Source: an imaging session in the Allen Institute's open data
# Stop, drink, run: responses to new pictures in visual cortex dip and rebound with a mouse's routine

A picture flashed again and again should draw a steadily weaker response from visual cortex. In this patch of mouse primary visual cortex (V1) it did not. Excitatory cells responded strongly to a picture's first flash, fell to 60% of that on the next two, and then climbed back to 82% although nothing on the screen had changed. Only after that did they begin a slow decline. The dip and rebound tracked the mouse, which stopped to drink after each new picture and then sprinted off again.

This was the animal's first day with these eight pictures. The picture decided which cells responded, and their strength varied with the mouse's routine. Running strengthened some cells and weakened others nearby. Beneath those swings lay a memory for each picture that lasted a minute or two. And the mouse's many wrong guesses came without any detectable false signal of change from these cells.

## The circuit and the task

Excitatory cells in layer 2/3 of V1 combine input from layer 4 with local excitation, inhibition and feedback, and send the result to higher visual areas. Here 83 of them, 175 µm below the surface, were imaged 31 times a second in one 130-day-old female mouse. They carried the calcium indicator GCaMP6f, which brightens when a cell fires. Response sizes are percentage increases in fluorescence, or ratios of them.

A natural photograph appeared for 0.25 s every 0.75 s, with grey in between. It repeated, typically about 24 times, until another replaced it. Licking at the change earned water, and licking early postponed the change. The hour held 168 changes and 156 omitted flashes. Five minutes of grey screen came before and after, and a short film closed the session.

The mouse had learned the task with other pictures and transferred it at once. It caught 157 of 163 scored changes, with a median delay of 0.35 s. It also began 500 unrewarded bouts of licking on repeated pictures. It ran for 86% of the task, and its median speed was 44 cm/s.

## Who responds, and when

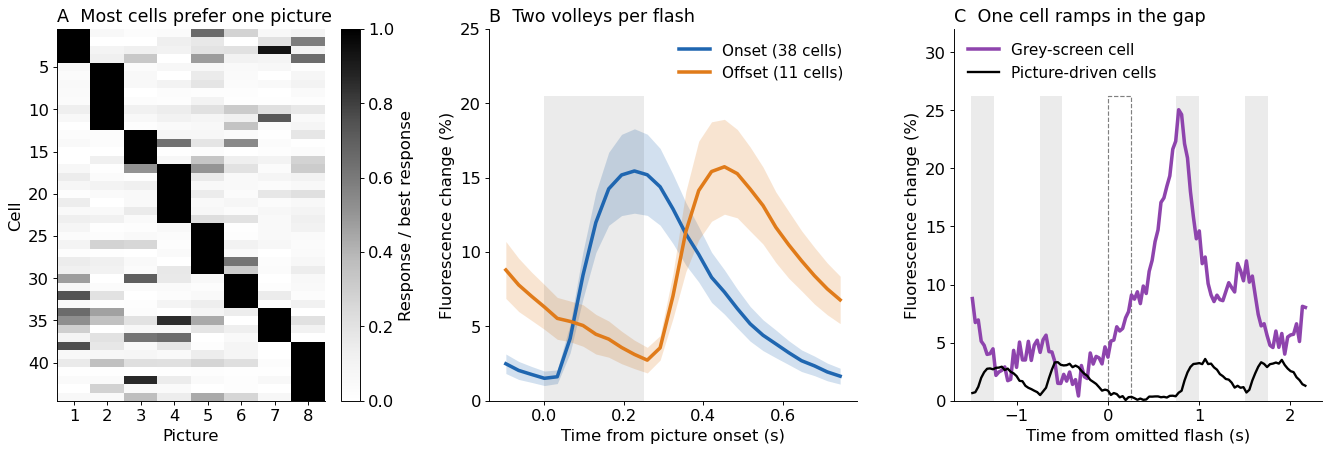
**1. Each picture recruits a handful of cells, in two volleys.** Forty-four of the 83 cells responded reliably to at least one picture, and 28 of those to only one (panel A). Any one picture drove just 6 to 11 cells. That was enough to identify the picture on 97% of held-out change flashes, against 12.5% by chance. Many of the remaining cells probably just lacked a suitable picture, since 18 of those 39 responded repeatably to the film.

Thirty-eight cells responded when a picture appeared, reaching half their peak after a median of 0.12 s. Eleven responded when it vanished, reaching half their peak 0.10 s after the screen went grey (panel B, where shading marks the flash). Five cells belonged to both groups, signalling the arrival of one picture and the departure of another. Offset responses were about as large as onset responses and were also selective, so the grey interval contained fresh activity about the picture just seen.

A likely explanation is that removing a picture reverses the local contrast step made by showing it. A cell that prefers darkening in its receptive field would fire when a dark patch arrives or when a bright patch leaves. Receptive fields were not mapped, so this is untested.

**2. The clearest response to an omission comes from a cell that prefers grey.** When a flash was omitted, the picture-driven cells as a group fell quiet. One cell instead ramped up through the gap, reaching an average of 25% just as the next picture arrived and cut it off (panel C). Two others showed much weaker rises.

The ramp resembles a signal of violated expectation. But this cell was far more active on the plain grey screen before the task, when there were no flashes to expect. There it supplied 69% of all the firing inferred from the 83 cells, against 4% during the task. Its ramp also depended on the animal's state, averaging 25% during running and 3% when the mouse stood still to drink.

The simplest reading is that pictures inhibit this cell and a longer gap lets it escape. In other mice doing this task, ramping between flashes was common in VIP interneurons viewing familiar pictures and rare in excitatory cells (eLife 2020, PMC7043888).

## The reward cycle runs through the visual response

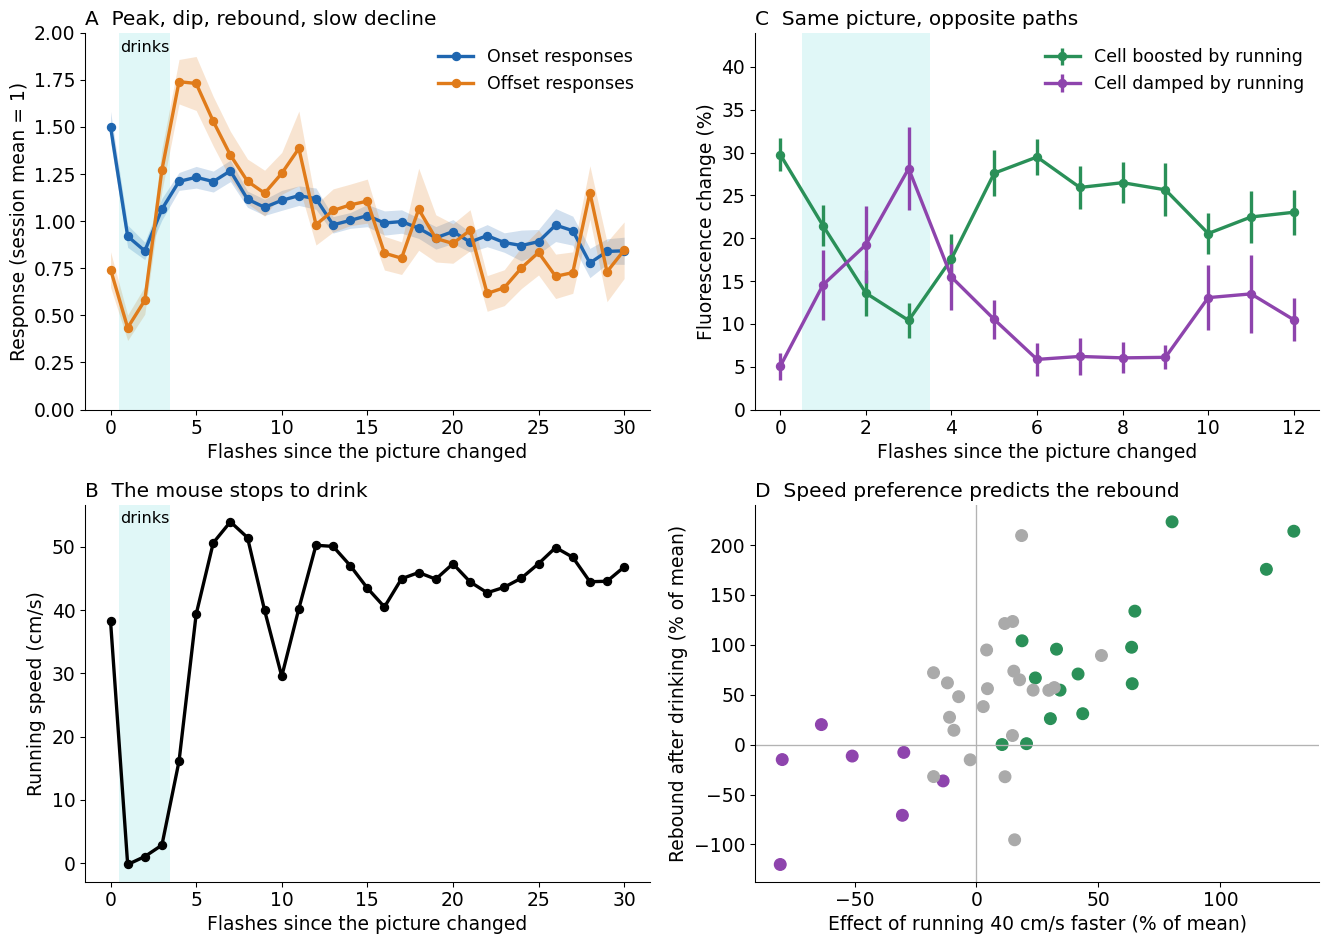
**3. What looks like fast adaptation is probably in part a pause to drink.** After a detected change, the mouse stopped within about 0.4 s and set off again at about 3 s (panel B). Onset responses traced the same course (panel A). Relative to the change flash, they were 60% on repeats one and two, 82% on repeats five to eight, and 62% by about the twenty-fifth. Inferred firing, which emphasises large bursts, fell further, to 22%, and rebounded only to 41%. Nineteen of the 44 driven cells rebounded significantly, and two moved the other way.

Offset responses swung further. They nearly tripled from the pause to the rebound, when they were twice as large as on the change flash itself. For these cells the newest picture was a rather weak stimulus, probably because its offset coincided with braking and licking.

The dip lasted longer when the mouse lingered most. On the 17 occasions when it took 3.5 s or more to restart, the onset response to the third repeat was 0.54 of the session average. On the 41 quickest restarts it was 1.17, although the picture had been shown equally often. Intermediate restarts looked like the quick ones, so this link rests on those 17.

Behaviour probably does not explain the whole dip. On the six missed changes the mouse slowed but kept running, and the first repeat still fell by about a third, although the second had largely recovered. Nor is speed alone enough. Its effect elsewhere in the task accounts for less than half of the onset rebound, and the rebound began on the third repeat, when the mouse was barely moving.

Fast adaptation therefore probably combines with a drop in cortical gain during drinking, which lifts as the animal prepares to run. Stopping, licking and reward came together and cannot be separated here. Comparing a change with the next few flashes would, in this mouse, probably overstate how much the cells adapt.

**4. Running turns some cells up and others down.** Well after each reward, the mouse kept slowing and accelerating while the same picture repeated. Across those flashes, faster running strengthened the responses of 15 of the 44 cells and weakened those of 7. About two cells in all would be expected by chance. An extra 40 cm/s raised the first group by a median of 42% of their mean response and lowered the second by 51%. The pooled onset response rose only 11%, concealing most of this. The mouse mostly slowed in order to guess, and licked on 87% of its slow flashes, but the affected cells kept their direction on flashes without licks.

Cells that preferred the same picture could follow opposite paths through the drinking pause (panel C). The contrast in speed preference was especially plain in two offset cells. Between speeds below 25 cm/s and above 50 cm/s, one cell's response grew from 2% to 14% while the other's shrank from 36% to 10%.

These preferences were fairly stable, correlating at 0.53 between separate halves of the data. They also predicted which cells rebounded after drinking (panel D, where coloured points are cells with a significant speed effect). That correlation was 0.60 when the two measures came from entirely separate flashes.

Running mainly scaled the visual response. In the 22 affected cells, its effect during ineffective pictures was less than a tenth of its effect during the preferred one, so movement did not simply add a signal. With pupil size, gaze and brain motion taken into account, nearly all kept their direction. Only about half remained significant, because tiny shifts of the brain closely tracked speed.

Other work shows that running recruits several classes of inhibitory cell, with effects that depend on the stimulus (eLife 2016, PMC5030095; Neuron 2018, PMC5946730). A reasonable guess is that each excitatory cell receives its own mixture of added inhibition and released inhibition. The result here is that a stop changes which cells speak loudest for a picture.

## Before the lick

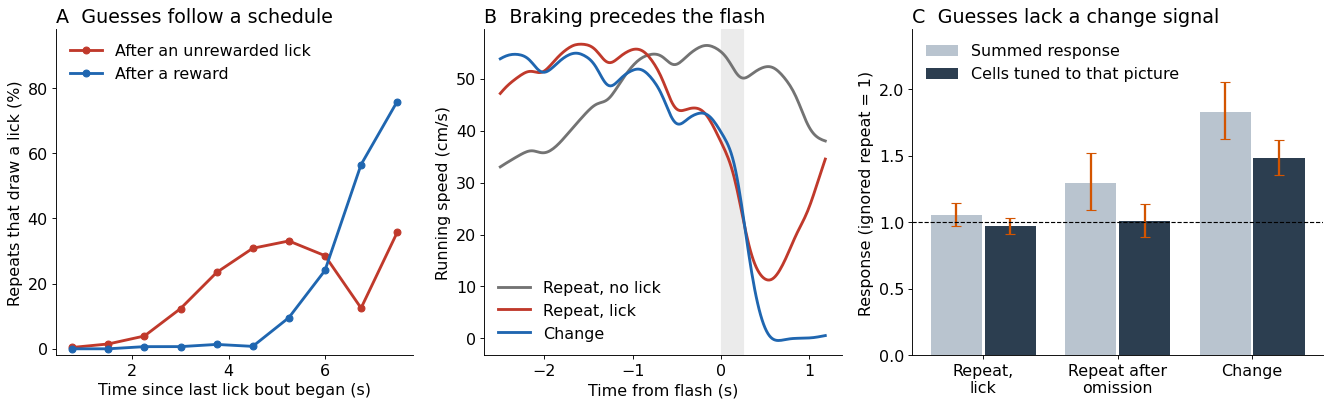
**5. Real changes enlarge the early response, but guesses do not.** The mouse's wrong licks followed a schedule (panel A). They came a median of 4.5 s after an unrewarded bout and about 6.8 s after a rewarded one. They were also visible in advance. In the half second before a repeat that drew a lick, the mouse had slowed to 43 cm/s, against 53 cm/s before ignored repeats at the same point in the schedule (panel B shows the unmatched averages). Its speed before real changes was similarly low, largely because changes tended to arrive when a guess was due. Yet the schedule alone would have caught only about 32% of changes, and the mouse caught 96%.

The cells distinguished the two kinds of lick. In the first quarter second, before almost all licks, their summed response to a change was 1.82 times that to an ignored repeat (95% interval 1.64 to 2.01). On 364 repeats that drew a lick it was 1.04 times (0.94 to 1.13; pale bars in panel C). Running speed was nearly equal on changes and guesses, so it cannot explain the difference. Inferred firing gave ratios of 3.6 and 1.0.

The change signal was unevenly shared. Of the 36 cells whose best response was at onset, 11 significantly favoured changes and 4 favoured later repeats. Cells tuned to the picture responded 1.5 times as strongly to a change (dark bars), and about two extra cells per picture joined in. The faint responses of all the other cells together grew 2.2-fold, but much of that is probably stray fluorescence from surrounding axons and dendrites, whose diffuse signal also doubled.

The pattern of activity did carry some warning of a guess. It picked the licked flash from a licked and an ignored one 69% of the time. But running before the flash did so 87% of the time, and the cells added nothing to running and timing together. Most guesses were probably prepared before the picture appeared, with the flash serving as a starting signal.

Omissions provoked extra guesses. The repeat after a gap drew a lick 53% of the time, where the schedule predicted 18%. A published model explains such licks by synapses that weaken with repetition and recover during a gap, so that an old picture looks partly new (PLoS Computational Biology 2021, PMC8480767). The support here is thin. The summed response rose to 1.3 times its usual size, as did the diffuse signal, but cells tuned to the picture responded no more than usual (1.01, interval 0.89 to 1.14).

Nor did the mouse seem to apply a simple threshold to this patch's activity. After omissions, summed responses were no larger when it licked than when it did not (1.25 against 1.38). The six missed changes averaged 1.77, though so few cannot rule out a weakened response. The patch carries evidence of change, but the size of its response did not predict the mouse's errors.

## Traces that outlast the picture, and a code that shifts within the hour

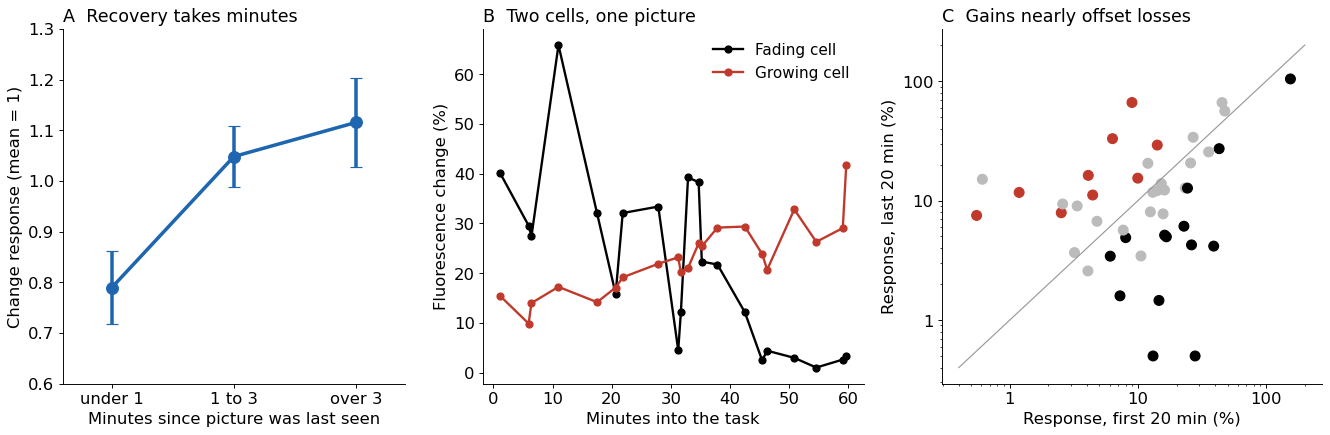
**6. Cells carry a slow trace of each picture.** Once the mouse was running again, responses kept fading. Within the 69 longest sequences, onset responses fell 25% between about 5 s and 19 s after the change, and offset responses fell 43%. Running speed was the same at both times, and the pupil differed by 2%, although a waning effect of the reward could contribute. Twenty-four of the 44 cells declined significantly with repetition, and two grew.

The loss outlasted the sequence. When a picture returned after less than a minute away, the summed change response was 0.79 of its average. After one to three minutes it was 1.05, and after longer absences 1.12 (panel A). The last two did not differ reliably, so most of the recovery took a minute or two. The correlation with time away was modest, 0.29 across 161 changes, but exceeded all of 1,000 shuffles. It allowed for picture identity, time in the session, speed, pupil and gaze. Cells tuned to the picture showed a smaller effect on their own, rising from 0.91 to 1.04, and 28 of the 36 onset cells leaned the same way.

This was not a general rise in excitability, because responses to the outgoing picture just beforehand were, if anything, smaller. The identity of that outgoing picture had no detectable effect on a cell's next response, though each pairing occurred only three times. The clearer influence was how recently the cell had seen its own picture.

The model mentioned above uses synapses that recover with a time constant of 1.5 s, far too fast to hold this trace. A slower process must be added, perhaps longer-lasting synaptic depression, accumulated inhibition or a slow fall in the excitability of the cells that fired. Stimulus-specific repetition effects lasting minutes are also known in monkey V1 (Cell Reports 2021, PMC8674536). One session cannot tell whether the trace here is special to new pictures.

**7. The leading cells change over the hour, probably in part because the eye moves.** New pictures might be expected to lose their force as they become familiar. The diffuse signal from surrounding axons and dendrites did weaken, by about a third. But the driven cells' combined response in the last 20 minutes was still 91% of that in the first 20, and the summed response to changes did not fade.

That steady total hid large individual shifts. Fourteen of the 44 cells faded significantly, to a median of 28% of their early response, while nine grew about fourfold (black and red in panel C). Cells preferring the same picture could move in opposite directions (panel B). A readout trained on the first 20 minutes identified 74% of late flashes, whereas one trained on other late flashes identified 88%.

A slipping focal plane may contribute. The imaged field slid about 33 µm sideways, and resting brightness changed by more than a tenth in 53 of the 83 cells. Those brightness changes did not predict which cells faded or grew, although a cell's sensitivity to brief movements of the brain did so weakly (a correlation of 0.36).

The eye is a somewhat stronger suspect. The pupil widened by 13% over the hour, and its centre moved by about 7% of its width. Each cell's sensitivity to small gaze shifts within a sequence predicted its change across the hour, with a correlation of 0.50. Even so, half or more of the change remained when early and late flashes were matched for horizontal gaze.

Part of what looks like learning is therefore probably a picture sliding across receptive fields. Behavioural changes are known to contribute to apparent drift in mouse visual cortex (eLife 2022, PMC9481246). The remainder could be plasticity or movement of the tissue, and this session cannot separate them.

## What this patch of cortex contributes

These cells report which picture is present through a few selective members, and how fresh it is through the strength of their response. Freshness is registered over a single flash, over tens of seconds and over a minute or two. The same response strength also varies with whether the mouse is drinking or sprinting, and with where its eye points. The picture still dominates, accounting for 20% of a typical driven cell's flash-to-flash variance, against 2% for running, licking and drinking.

A downstream area therefore cannot safely read a rise in one cell as a change in the world. Pooling helps, because the opposing effects of running partly cancel while the response to change survives. Whether the brain reads these cells that way is a guess. The evidence is correlational and comes from one small field in one unusually active mouse, with no familiar pictures on the same day for comparison.

